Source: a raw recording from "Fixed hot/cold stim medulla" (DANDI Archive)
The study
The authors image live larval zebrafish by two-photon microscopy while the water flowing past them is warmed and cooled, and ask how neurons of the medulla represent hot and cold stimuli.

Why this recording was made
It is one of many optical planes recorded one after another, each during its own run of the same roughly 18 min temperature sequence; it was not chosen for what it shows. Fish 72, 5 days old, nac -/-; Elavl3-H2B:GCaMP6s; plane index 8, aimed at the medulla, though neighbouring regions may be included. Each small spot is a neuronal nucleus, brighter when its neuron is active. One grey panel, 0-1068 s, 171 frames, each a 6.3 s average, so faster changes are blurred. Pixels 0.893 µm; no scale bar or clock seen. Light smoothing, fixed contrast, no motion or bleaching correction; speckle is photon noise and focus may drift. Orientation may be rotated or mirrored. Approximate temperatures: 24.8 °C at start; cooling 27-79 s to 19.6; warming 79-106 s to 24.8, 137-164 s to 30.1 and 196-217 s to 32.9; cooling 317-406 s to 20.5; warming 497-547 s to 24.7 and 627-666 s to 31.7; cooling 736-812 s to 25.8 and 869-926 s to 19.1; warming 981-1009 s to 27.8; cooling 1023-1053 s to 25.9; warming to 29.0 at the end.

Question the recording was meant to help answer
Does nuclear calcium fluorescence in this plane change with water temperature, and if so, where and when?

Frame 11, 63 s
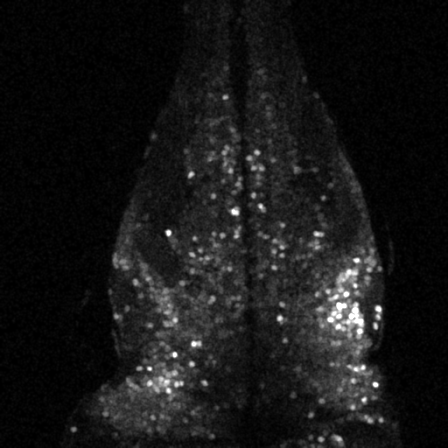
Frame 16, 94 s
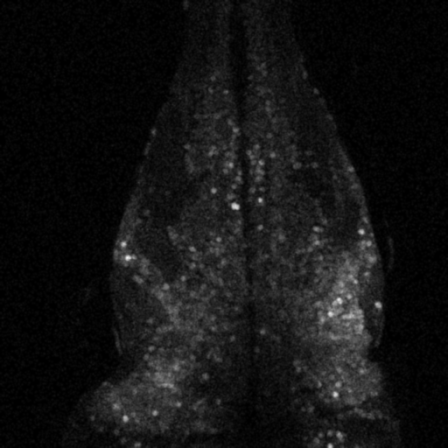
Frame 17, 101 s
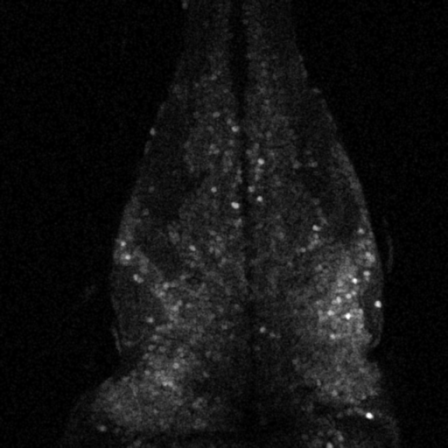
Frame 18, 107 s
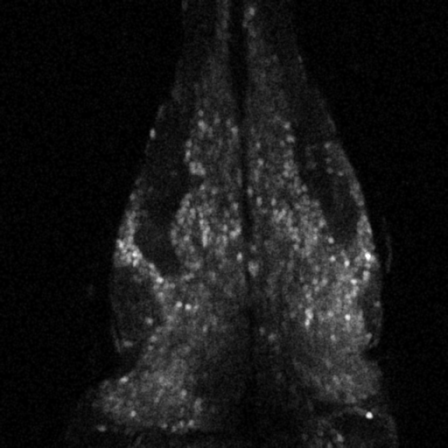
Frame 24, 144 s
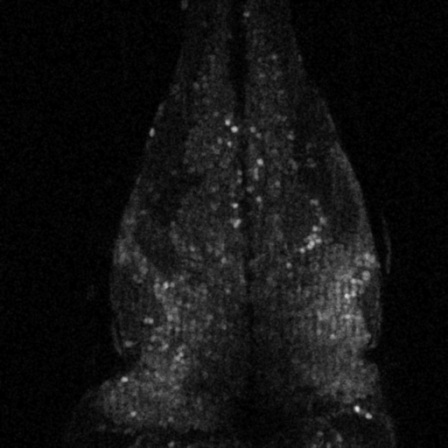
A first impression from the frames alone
Two-stage cold recruitment: the cluster starts from any temperature, the broad population waits for about 21-23 °C. Seen: in the three deep coolings, which start near 25, 33 and 24.5 °C at different rates, most of the broad population reaches half strength near 21-23 °C. The cluster is already bright near 26 °C at 364 s and near 28 °C at 785-792 s. The cooling that ends at 25.8 °C leaves the cluster lit at 823 s with no lasting broad wave. Inference: a rate-sensitive stage seems to coexist with a stage gated by absolute cold, yet the broad population fades during holds although the water stays cold, so a pure threshold fails. A gate plus adaptation, or integration of the cluster's output, could explain both. Slower calcium clearance in the cold may add to the signal.

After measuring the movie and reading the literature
Hindbrain cold cells track temperature and recent change
In larval zebrafish, many hindbrain neurons light up when water cools below about 25 °C but respond little to an equally large cooling that stops near 26 °C, and most of them light up at a warmer point when the fish starts from about 32 °C than when it starts from about 25 °C.

Cooling the water lights up much of this hindbrain plane. The first reader proposed two stages: a lateral cluster that answers any cooling, and a broad population that waits for about 21-23 °C.

What speaks against that comes first. The 21-23 °C agreement comes from scaling each cooling to its own peak. At a fixed brightness, the broad regions cross 2.6-5.5 °C warmer in C2, from 32 °C, than in C1, from 25 °C, and the shift remains at five brightness levels. Across six movies and three fish, 547 of 644 testable nuclei shift this way and 50 the other way. The cluster shifts too and is already partly lit at 25 °C. Silencing it, or reordering the ramps, cannot be done here.

The description itself largely holds. The cluster reaches half strength earlier (23.4, 26.4, 23.3 °C). Cooling from 31.7 to 25.8 °C brings it to half its range but the paramedian columns to 7 %. Cooling from 24.5 to 19.1 °C, of similar size and slope, drives both. The same whole-field contrast appears in 5 of 5 other movies, so degrees cooled alone do not explain the response. Signals also fade in steady cold, so level alone does not either.

Models agree that both ingredients are needed. Level alone predicts held-out coolings poorly (R2 0.17-0.63), as does a fixed gate with fading output (about 0 to 0.80). Temperature minus part of its recent average does better (0.62-0.90), but a cold gate multiplied by cooling rate is close (0.54-0.95) and wins 2 of 10 comparisons. The form of the combination is therefore open. Nuclei form a skewed continuum, with two classes favoured in 2 of 5 movies and not in the rest, and early nuclei are not significantly grouped in space in any of the five. The compact cluster rests on one plane of one fish.

Could processing produce this? The 6.3 s averaging is short against these ramps. The field drifts up to 12 pixels with temperature, but alignment and focus at the end of the ineffective cooling resemble the cold state. Cold raises the background about 20 % and may brighten or slow the indicator. The temperature record is straight segments, so a curved ramp could inflate part of the shift. The order of coolings never varies.

The nearest opened paper finds cool coding relative to the adapted temperature in mouse cortex; another reports a general calcium surge in zebrafish hindbrain at 11 °C. No source paper was found, and the record reports no tuning. What remains is a new case of a known kind: a repeatable, history-dependent cold response in fish hindbrain. Adaptation site, circuit order and the two-stage hierarchy are untested.

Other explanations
(a) Two discrete stages, with a rate-sensitive cluster and an absolutely gated broad population, perhaps driven by the cluster. For: cluster earlier, C3a 0.52 against 0.07; level x rate fits almost as well; two Gaussians beat a skew-normal in 2 of 5 movies. Against: fixed-level shift in 547 of 644 nuclei; the cluster also depends on level; two Gaussians lose in 2 and tie in 1; early nuclei are not significantly grouped in 0 of 5 movies reaching p<0.05 (p 0.057, 0.96, 0.12, 0.056, 0.93). About 15 %. The causal link cannot be tested here.
(b) Fixed absolute threshold, with or without output fading. Against: shift at all levels and poor prediction. Below 5 %.
(c) Pure degrees-cooled or rate detector. Against: C3a and C3b are similar in depth (5.9, 5.4 °C) and slope (0.078, 0.095 °C/s) but the whole-field response is about 3 to 6 times larger in C3b in five movies, with no C3a rise in the sixth. About 5 %. The pair is imperfect: C3b is about 20 % faster and follows C3a.
(d) Temperature-dependent indicator or general cold calcium surge. For: background rises about 20 %; a cold surge is published (PMC8996001). Against: sparse two- to three-fold signals that fade in steady cold. About 10 % as main cause.
(e) Drift or focus: below 5 % as main cause.
(f) Straight-segment temperatures. If the true ramp is curved, mid-ramp temperatures in the long C2 cooling could be off, so part of the 2-3 °C shift may be false. Raw temperature logs were not available.

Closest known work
Nearest: PMC9946826 (opened at passages), mouse cortex. Same: transient and sustained cool cells, cooling coded relative to the adapted temperature, stated as consistent with primary afferents and spinal cord. Differs: mammal, cortex, brief skin steps; there cool coding follows size of change, here absolute level also matters. What is left as new is the joint dependence on level and history in larval zebrafish hindbrain.
PMC8996001 (opened), larval zebrafish with a nuclear indicator. Same: cooling raises hindbrain calcium widely. Differs: cooling to 11 °C as anaesthesia; no thresholds or history dependence in the passages read.
PMC9831669 (not opened): mouse spinal interneurons tuning cold sensitivity. PMC13742151 (not opened): cold-responsive parabrachial neurons in mouse. PMC9889708 (not opened): TRPM8 in cold Xenopus tadpoles. A zebrafish heat-circuit paper recalled from memory could not be opened; a lead only.

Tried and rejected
A first per-nucleus crossing analysis let many nuclei cross at ramp start from noise or prior activity; it was replaced by regional spot energy and by a stricter per-nucleus test that drops nuclei already lit (644 of 856 kept). Registration failed once and was redone. Explicit gate x output-adaptation and gate x rate models were added on review: the first was rejected, the second could not be. A gain-only reading of the C2 shift was checked by crossings at five levels; the shift stays at all five. Two-class nuclei and spatial grouping were tested and are unresolved or absent. The per-nucleus C3a count is biased, because nuclei were chosen for rising in the other coolings; the unselected whole-field ratio is the safer number. Not possible here: varied order or ramps, flow-only control, silencing the cluster.

